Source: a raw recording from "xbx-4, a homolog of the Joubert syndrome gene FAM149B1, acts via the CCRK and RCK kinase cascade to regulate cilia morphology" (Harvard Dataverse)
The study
The authors filmed GFP-tagged XBX-4 in sensory cilia of live C. elegans, wild type or dyf-18 mutant (DYF-18 is the worm CCRK kinase), in amphid, AWA and phasmid neurons, to make kymographs and measure particle velocities. All recordings were deposited, including those filed as not moving or discarded, so particle movement should not be assumed.

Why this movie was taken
It is one of several recordings of phasmid cilia, in the tail, in the dyf-18 mutant. Grey is XBX-4::GFP, expressed from the xbx-4 promoter (promoter and tag order inferred from the file name). Dendrites and tissue autofluorescence can also appear. Single panel, single focal plane, one channel (488 nm), 512 x 512 px, 0.133 µm per pixel; 271 frames about 0.301 s apart, 0 to 81.2 s. No stimulus is recorded; age, immobilisation and body orientation are unknown. Light smoothing, fixed contrast with gamma 0.5 (brightest spots may clip), no bleach correction. The stack was probably motion-aligned by the authors, so shifting black edges and whole-image jumps or rotations may be artefacts.

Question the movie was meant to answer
Where is XBX-4::GFP in phasmid cilia of a dyf-18 mutant, and does any of it move along them?

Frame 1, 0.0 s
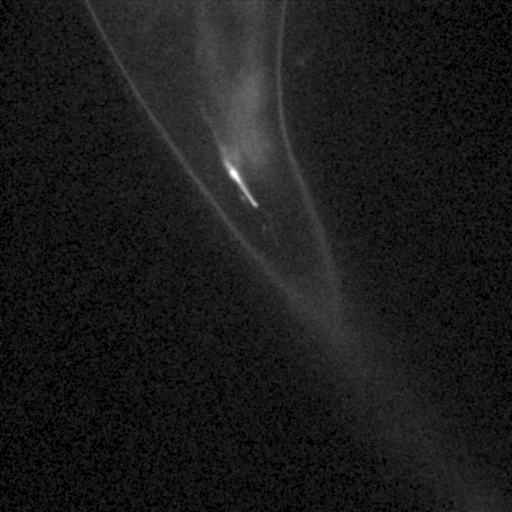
Phasmid neurons PHA and PHB, paired on each side of the tail, are chemosensory cells. Each sends a dendrite backward to a sensory cilium in a channel formed by sheath and socket glia. The cilium is built on a microtubule axoneme, with doublets in the middle segment and singlets distally. Intraflagellar transport (IFT) supplies it, with kinesin-2 motors carrying trains tipward and dynein returning them, typically at around a micrometre per second. DYF-18 belongs to a kinase pathway that, in other work, regulates cilium length and motor behaviour. The experiment asks whether XBX-4 still enters cilia without normal DYF-18, and whether it travels.

XBX-4 does reach the cilium in this mutant: XBX-4::GFP fills a straight rod pointing toward the tail tip, continuous with a faint dendrite from the anterior side. It is most concentrated in a swelling near the dendrite end, probably the ciliary base, then extends about 5–6 µm and falls off sharply. That edge could be the cilium tip, a middle-segment boundary, or where the cilium leaves focus; much fainter traces lie beyond it. PHA and PHB cilia may overlap here. The hazy signal anterior to the rod is probably tissue autofluorescence. One frame cannot separate moving from anchored protein.

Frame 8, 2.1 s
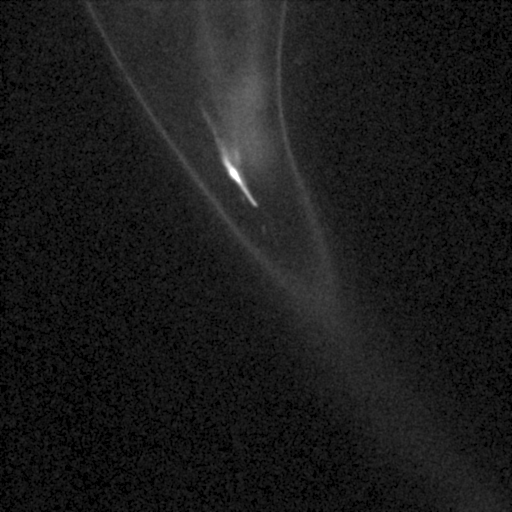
The cilium keeps the same XBX-4 layout over these two seconds, with a concentrated pool near its base, a thinner rod beyond, and an abrupt distal end that stays in place. A train at about a micrometre per second would have covered roughly 2 µm, over a third of the rod, yet no distinct spot can be followed along it in either direction. That does not rule out transport: dim trains could be hidden by the abundant XBX-4 already in the shaft, and the interval is short.

At 1.8 s, within a single 0.3 s step, the basal swelling, the dendrite and a short second prong beside the base brighten together, while the distal rod and a faint patch lying beside it dim. The tail outline moves by 0.1–0.3 µm relative to the cilium at about the same time. XBX-4 gathering at the base should build up gradually and would not brighten the dendrite and prong in the same instant, so a small tilt of the tail toward the dendrite's focal plane is much likelier. The weak spot beyond the rod does not clearly change. The prong may be the dendrite ending of the neighbouring phasmid neuron.

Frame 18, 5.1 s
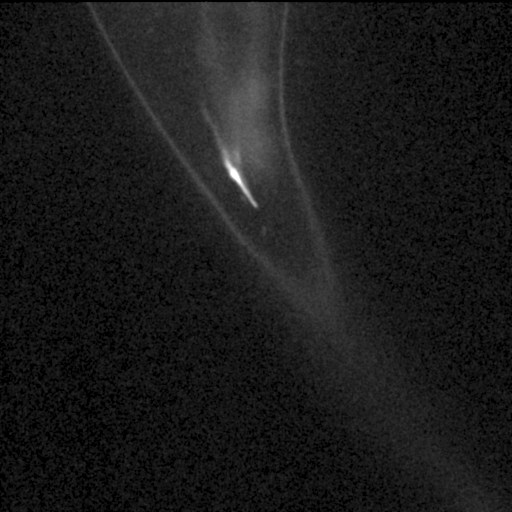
The XBX-4 distribution along the cilium is essentially unchanged over these three seconds: the pool near the base, the thinner shaft and the sharp distal end keep their relative positions, apart from a slight shift shared by the whole tail. The dendrite and second prong remain visible, and the basal pool shows no clear further gain, so there is no sign of progressive accumulation there.

A train moving at about a micrometre per second would now have had time to cross more than half the rod, yet no XBX-4 particle can be followed in either direction. Much of the protein is probably held on the axoneme or ciliary membrane, or is exchanging without a net change. Steady traffic of small trains could give the same appearance.

The faint spot roughly 3 µm beyond the rod also stays put, which argues against a travelling train. It may be a dim distal stretch of this cilium, or part of a neighbouring one.

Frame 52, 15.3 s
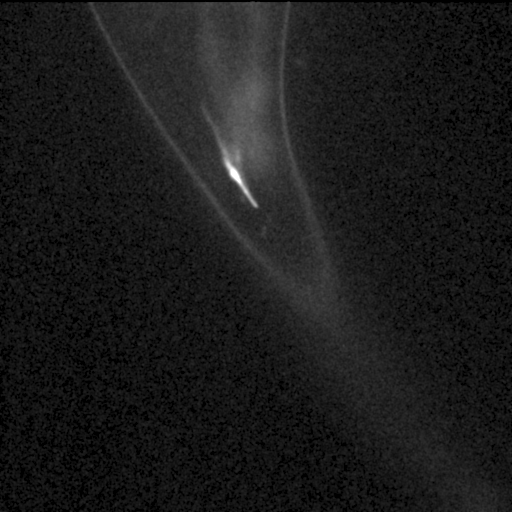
XBX-4 keeps its overall layout in the cilium for another ten seconds, with the basal pool, thinner shaft and sharp distal end all in place. The middle of the shaft brightens by roughly 15% during this interval, and the distal shaft by about 10%. These gains build up in place, with no spot running into them from either end, and the dendrite does not brighten. A slight tilt bringing the shaft into better focus is the simplest cause, although a slow local gain of XBX-4 would look similar.

An IFT train at about a micrometre per second could cross the rod in five or six seconds, so this interval allows roughly a full trip out and back. Followed at every 0.3 s step, no XBX-4 particle can be traced along the shaft. Isolated trains carrying more than about a fifth of the shaft's brightness are therefore unlikely, while dimmer or closely spaced ones remain possible. The bright base clips, so small changes there would be missed.

The faint signal beyond the rod stays put. It is an elongated, double spot, and a separate, even fainter curved thread runs beside it toward the tail tip. The thread could be a dim distal stretch, a neighbouring cilium, or the lining of the phasmid channel. The persistent second prong still fits a neighbouring dendrite ending.

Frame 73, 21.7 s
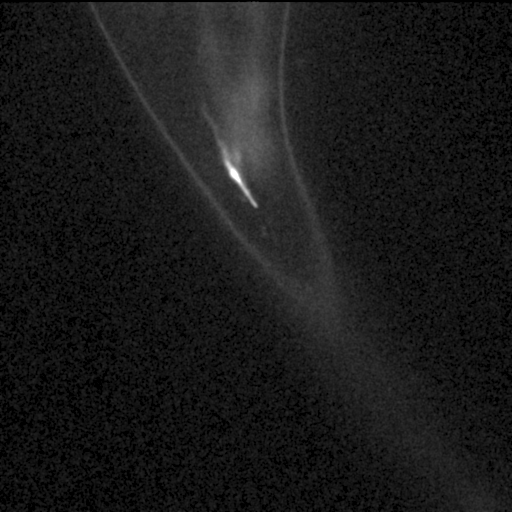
XBX-4 keeps the same distribution in this dyf-18 mutant cilium for another six seconds, again about the time an IFT train at a micrometre per second would need to cross the rod. The basal pool stays in place, the shaft keeps its taper, and no particle can be followed along it. The simplest reading is still a large resident or slowly exchanging XBX-4 pool that could hide dim trains.

The distal boundary neither advances nor retreats, and it remains crisp. A cilium tilting out of focus would usually fade gradually, so this sharpness modestly favours a real boundary, either the cilium tip or the limit of the XBX-4-rich zone.

The weak double spot beyond the rod flickers without travelling. The curved thread beside it is too dim to see reliably in any one frame, but it emerges in the same place when the frames of this interval are averaged, so it is a fixed structure rather than noise. Whether it is a distal ciliary stretch cannot be told, because a cuticle-lined channel could also look like this.

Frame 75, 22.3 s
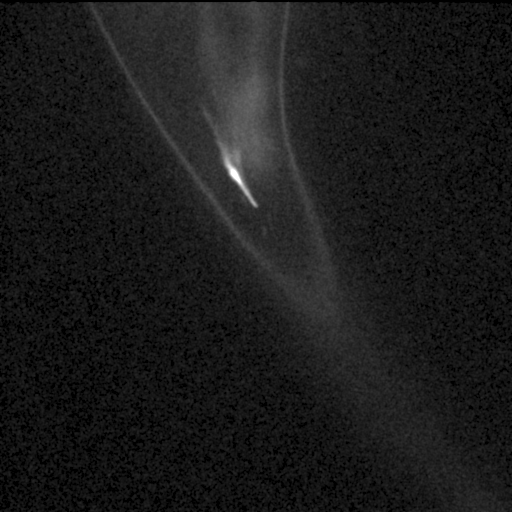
XBX-4 did not visibly redistribute in this 0.6 s. The basal pool, the tapering shaft and the sharp distal end stay where they were, and so do the dendrite and the second prong beside the base. The faint signal beyond the rod weakens slightly without shifting, which is within its usual flicker.

The interval is too short to test net transport, but it does show how hard trains would be to detect. At about a micrometre per second, a train would advance only about 0.3 µm between consecutive frames, close to the resolution limit, and 0.6 µm in all, roughly a tenth of the rod. A bright, isolated XBX-4 train on the thin shaft might just show as a stepping spot, and none does. A dim train against the resident protein would probably be missed, so movement remains unresolved rather than excluded.

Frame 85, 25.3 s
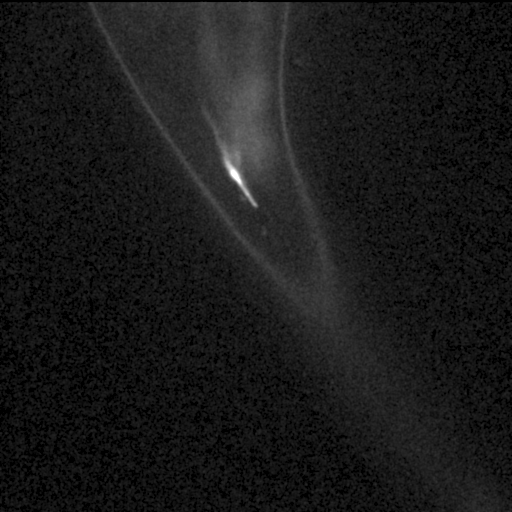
XBX-4 stays distributed as before in this dyf-18 mutant cilium, with the basal pool, narrower shaft and distal boundary all holding their positions over three seconds. A train at about a micrometre per second would cover roughly half the rod in this time, but no XBX-4 spot can be followed along the shaft in either direction, and neither end shows a lasting gain.

The shaft and dendrite look slightly dimmer by the end. Since the tail outline also changes subtly, a small focus shift or tilt is likelier than XBX-4 leaving the cilium, and some bleaching could contribute. The weak spot beyond the rod flickers but remains in place, so it gives no sign of being cargo in transit. The continued stability fits a retained or slowly exchanging XBX-4 pool, while dim trains or balanced two-way traffic could still be hidden within it.

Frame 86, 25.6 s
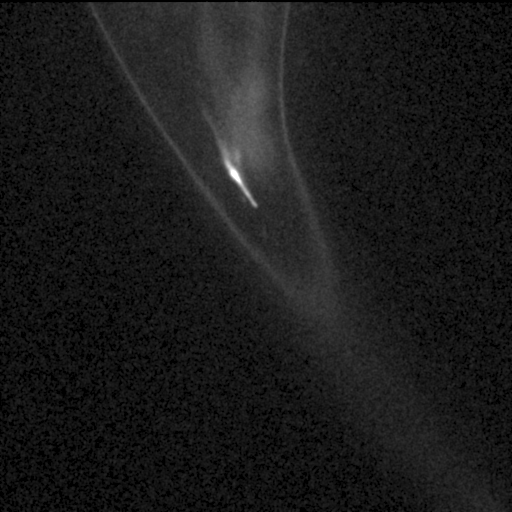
XBX-4 did not visibly redistribute in this single 0.3 s step. The basal pool, thin shaft and sharp distal end keep their places, as do the dendrite and the second prong beside the base. An IFT train at about a micrometre per second would advance only some 0.3 µm here, so this stillness says little about whether XBX-4 is being carried.

The weak signal beyond the rod is hard to make out by eye, but it does not fade measurably between these two moments and no matching spot appears to either side. It gives no sign of cargo leaving or of XBX-4 being lost from a distal segment. A mostly resident or slowly exchanging ciliary pool still fits, with weak traffic unresolved.

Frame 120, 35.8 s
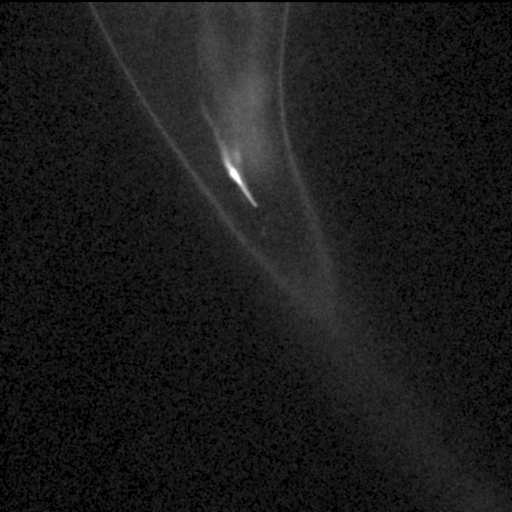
XBX-4 keeps its layout in this dyf-18 mutant cilium for a further ten seconds, about long enough for an IFT train to travel out and back. The basal pool, thin shaft and sharp distal end hold their places. The distal third of the shaft does dim by roughly 15% from about 31 s, while the middle stays nearly as bright. Nothing can be followed moving away from it, and the tip does not shift, so the distal shaft leaving the focal plane slightly is likelier than XBX-4 being carried off, although a slow local loss cannot be excluded.

Followed at every 0.3 s step, no XBX-4 particle can be traced along the shaft in either direction. This argues against bright, isolated trains as well as against bulk redistribution. A retained or slowly exchanging pool still fits, and dim trains remain possible.

The weak XBX-4 signal beyond the rod persists at essentially the same place throughout, near the detection limit. That makes a dim, fixed structure likelier than noise, perhaps part of this cilium or of a neighbour. The dendrite and second prong show no lasting change.

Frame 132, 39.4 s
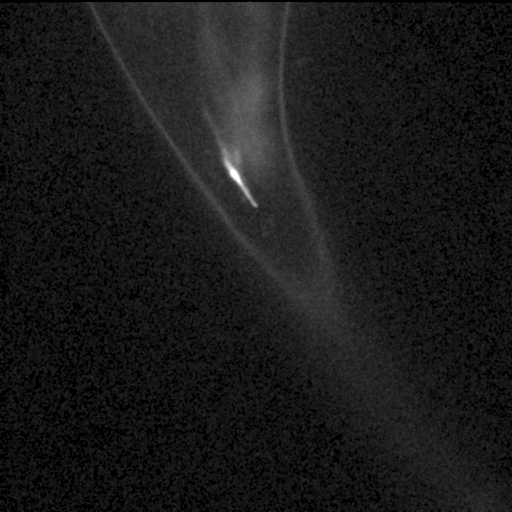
XBX-4 shows no net transfer along this dyf-18 mutant cilium over 3.6 s. The basal pool, the tapering shaft and the sharp distal end all stay in place. A train at about a micrometre per second would have left a series of steps covering more than half the rod, but no such series can be followed in either direction. A bright, isolated train along the thin shaft is therefore unlikely in this window, while dim or closely spaced trains could still be hidden by the resident XBX-4.

The distal third of the shaft remains dimmer than its middle, whereas the dendrite changes by no more than a percent or so. Nothing here suggests XBX-4 passing from dendrite into cilium.

Beyond the rod, the weak spot is accompanied by a second faint patch closer to the rod's end. The patch lies on the dim curved thread that runs beside the spot and persists in the same place, so it is part of a fixed structure glimpsed above the noise rather than moving cargo.

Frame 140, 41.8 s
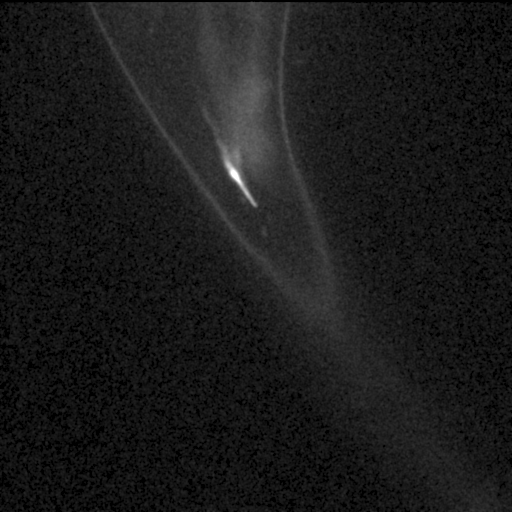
XBX-4 again shows no net redistribution along this dyf-18 mutant cilium over 2.4 s. The basal pool, tapering shaft and sharp distal end keep their positions, and no spot can be followed stepping along the shaft, although a train at about a micrometre per second would have crossed nearly half of it. A mostly retained or slowly exchanging pool remains the simplest reading, with dim or closely spaced trains still possible within it.

The weak XBX-4 signal beyond the rod looks like a small spot at its usual place, while the second patch nearer the rod's end is harder to see. No signal can be followed from one to the other. Averaging over this interval still shows the spot and, beside it, the faint curved thread to which the patch belongs. Both are therefore fixed structures, and their changing visibility in single views is noise rather than XBX-4 in transit.

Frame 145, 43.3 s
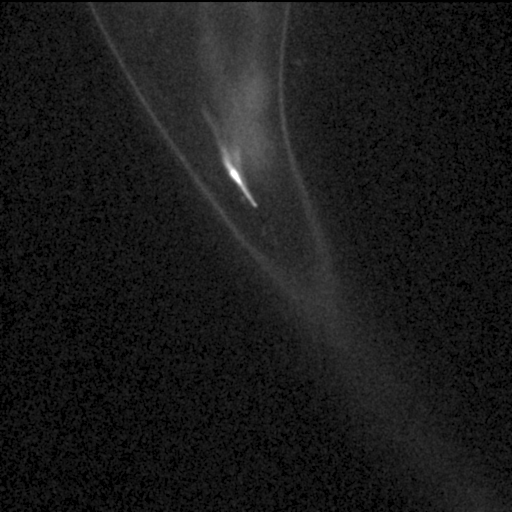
XBX-4 still does not redistribute in this dyf-18 mutant cilium. Over 1.5 s the basal pool, tapering shaft and sharp distal end keep their positions. A train at about a micrometre per second should have advanced in small, linkable steps over about a quarter of the rod, yet none can be traced in either direction. That makes a bright, isolated train unlikely here. Dim or closely spaced trains could still be lost in the resident XBX-4.

The weak spot beyond the rod stays in place, flickering near the detection limit. A faint patch beside the distal shaft looks slightly clearer at the end of the interval. It is not new: it has kept the same position off the cilium's axis since the first frame, and its change here is small. A fixed, out-of-focus structure, perhaps part of a neighbouring cilium, explains it better than XBX-4 travelling along this axoneme.

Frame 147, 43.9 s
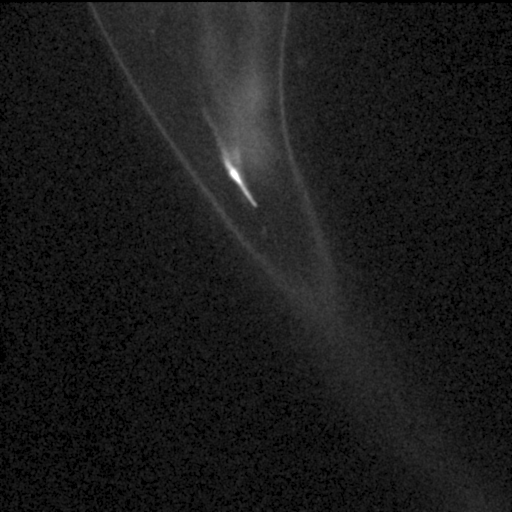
XBX-4 did not visibly redistribute in this dyf-18 mutant cilium over 0.6 s. The basal pool, tapering shaft and sharp distal end keep their positions, and no spot steps along the shaft. An IFT train at about a micrometre per second would advance only about a tenth of the rod in this time, so the stillness adds little about transport beyond fitting a mostly retained or slowly exchanging pool.

The faint patch beside the distal shaft peaks slightly midway and then returns to its usual level without leaving its place, which fits a fixed structure flickering with noise and focus rather than cargo. The weak spot beyond the rod behaves in the same way. Neither gives any sign of XBX-4 in transit.

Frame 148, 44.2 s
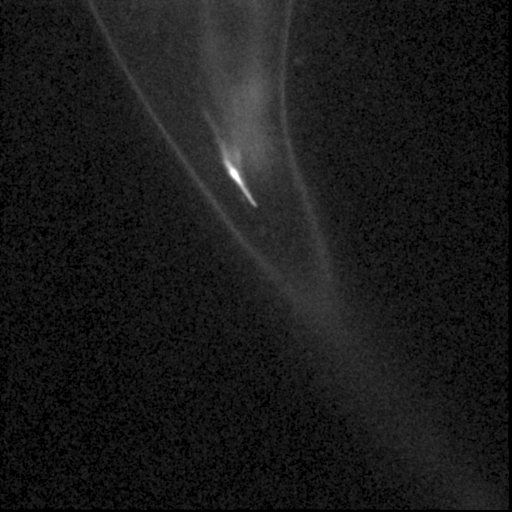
XBX-4 did not visibly redistribute in this 0.3 s step, although the tail itself probably moved. The alignment edges jump by about 0.4 µm, and one side of the body outline shifts by roughly a tenth of a micrometre relative to the cilium, outward near the ciliary base and inward closer to the tail tip. This is probably a small twitch or roll of the animal, with registration holding the cilium in place.

The basal pool, tapering shaft and sharp distal end keep their shape through this movement, with no XBX-4 spot displaced along the shaft. The second prong beside the base stays as bright as before. The weak spot beyond the rod dims without reappearing elsewhere, which a slight tilt or noise explains better than XBX-4 leaving it. A train would advance only about 0.3 µm here, no more than the tail's own movement, so this step cannot test transport.

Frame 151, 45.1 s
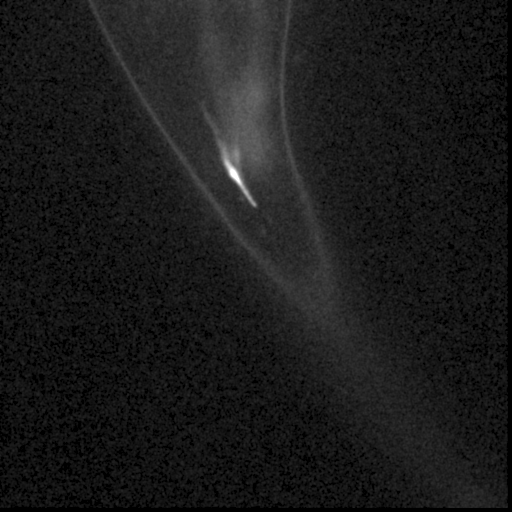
The dyf-18 mutant cilium keeps the same XBX-4 layout over 0.9 s, with the basal pool, tapering shaft and sharp distal end in place. The second prong beside the base brightens above its level before the probable twitch, and the dendrite becomes slightly clearer too. The shaft and tip do not advance, and the tail outline remains shifted by about a tenth of a micrometre relative to the cilium. The tail has therefore probably settled into a slightly different tilt, with the dendrite endings closer to focus, rather than returning to its earlier one. XBX-4 moving into the dendrite would not be expected to act on two separate processes so quickly.

The weak spot beyond the rod is still detectable at its usual place, and a very faint patch between it and the rod's end falls on the fixed curved thread beside it. A train at about a micrometre per second would have covered under a fifth of the rod, and none can be traced, so weak transport remains unresolved.

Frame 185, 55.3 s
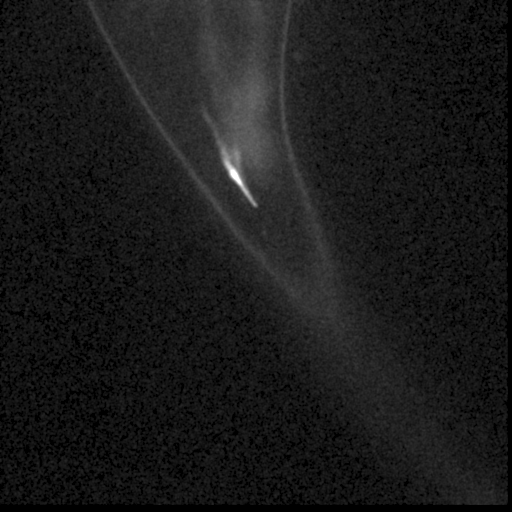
XBX-4 holds its layout in this dyf-18 mutant cilium for another ten seconds, time for an IFT train at about a micrometre per second to travel the rod and return. The basal pool, tapering shaft and sharp distal end stay in place. Followed at every 0.3 s step, no XBX-4 particle can be traced in either direction, so bright, isolated trains are unlikely. A mostly retained or slowly exchanging pool still fits, with dim traffic possible.

The second prong and the dendrite are now brighter than before the probable twitch, and the prong separates more clearly from the dendrite. The distal shaft is about 15% dimmer, and the faint patch beside it has dimmed too. XBX-4 returning to the base could produce the same contrast, but the change set in with the tail's movement and nothing travels along the shaft. A lasting small tilt, bringing the dendrite endings into focus and the distal shaft out of it, explains all of these together. The prong still fits a neighbouring dendrite ending.

Beyond the rod, the weak spot and the faint curved thread beside it both persist in averaged frames, so they are fixed structures.

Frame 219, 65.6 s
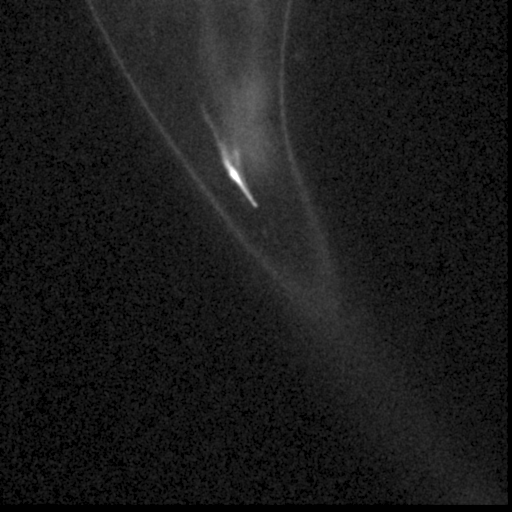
XBX-4 keeps its layout in this dyf-18 mutant cilium for another ten seconds. The basal pool, tapering shaft and sharp distal end hold their places. Followed at every 0.3 s step, no XBX-4 particle can be traced along the shaft, which argues against bright, isolated trains but does not show that the protein is immobile.

The distal boundary has now held its place for over a minute, to within about 0.1 µm. If it is the true tip, the cilium is neither growing nor shortening measurably. That says little about DYF-18's role in length control, because cilia in other systems usually change length over many minutes or longer.

The distal shaft regains most of the brightness it had lost, while the second prong and the dendrite dim slightly. This is the opposite of the earlier change and again involves separate structures together, so the tail easing back toward its former tilt is likelier than XBX-4 flowing out to the tip. The second prong remains distinct, and the weak spot beyond the rod stays detectable at its usual place, again fitting a dim, fixed structure.

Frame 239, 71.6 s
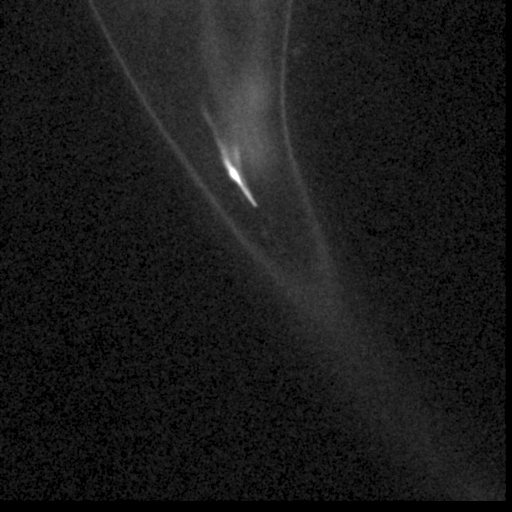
XBX-4 keeps its distribution in this dyf-18 mutant cilium for another six seconds, about one trip along the rod for an IFT train at a micrometre per second. The basal pool, tapering shaft and sharp distal end stay in place, and neither end gains lastingly. A bright, isolated train on the thin shaft should have left a series of 0.3 s steps, but none can be followed in either direction. A mostly retained or slowly exchanging pool still fits, with dim or closely spaced trains unresolved.

The second prong and the dendrite keep their brightness, with the prong if anything slightly clearer by the end, and the distal shaft is also steady. Nothing therefore points to XBX-4 moving between dendrite and cilium. The weak spot beyond the rod stays barely visible at its usual place, again as a dim, fixed structure would.

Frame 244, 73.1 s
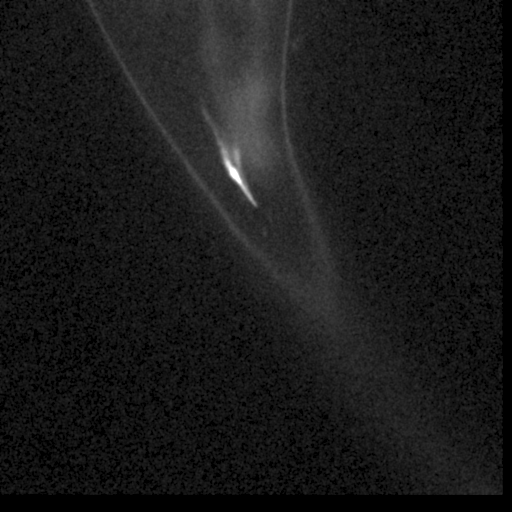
XBX-4 did not travel visibly along this dyf-18 mutant cilium over 1.5 s. The basal pool, tapering shaft and sharp distal end keep their positions at every 0.3 s step. A train at about a micrometre per second would have advanced across roughly a quarter of the rod, but no spot can be linked along it in either direction. This again makes a bright, isolated train unlikely in this window, while dim or closely spaced trains could still be hidden by the resident protein.

The tail probably moves again here. The second prong brightens through the interval and jumps at 73.1 s, together with the dendrite, while the distal shaft dims by about a tenth in the same step. The alignment edges jump by several tenths of a micrometre at that moment, and the tail outline has shifted by up to about 0.1 µm relative to the cilium. The middle of the shaft also brightens for about a second and then falls back, without any spot moving on from it. A small tilt toward the dendrite endings explains this combination better than XBX-4 leaving the shaft for the base.

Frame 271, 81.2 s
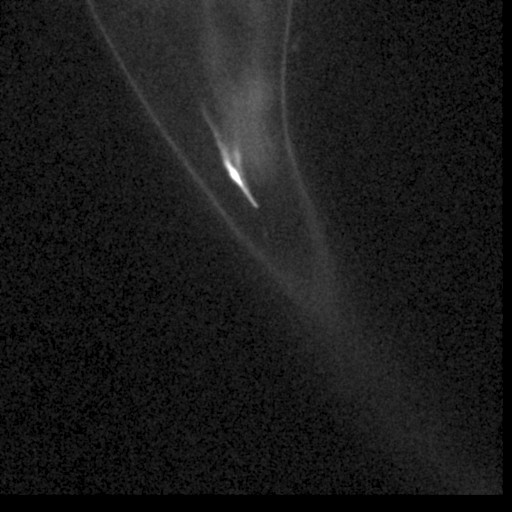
XBX-4 keeps its layout in this dyf-18 mutant cilium through the final eight seconds, longer than an IFT train at about a micrometre per second would need to cross the rod. The basal pool, tapering shaft and sharp distal boundary persist, and no particle can be followed along the shaft. The second prong stays brighter and the distal shaft slightly dimmer than before the last tail movement. The rod's end sits only about 0.1 µm further toward the tail tip, and the weak spot beyond it has shifted the same way, so the changed tilt is likelier than growth.

Over 81 s, XBX-4 is in this mutant cilium, concentrated near its base, with no traceable movement. Particles carrying about 15–20% of the shaft's brightness and crossing it at 0.3–1 µm/s would almost all have been noticed. In another dyf-18 phasmid recording of this deposit, XBX-4 does run tipward, at about 0.3–0.4 µm/s, so losing normal DYF-18 does not by itself stop it. A largely retained or slowly exchanging pool is the simplest explanation here, with dim, short or closely spaced runs still possible. One mutant cilium cannot say whether DYF-18 changes XBX-4's location or transport.

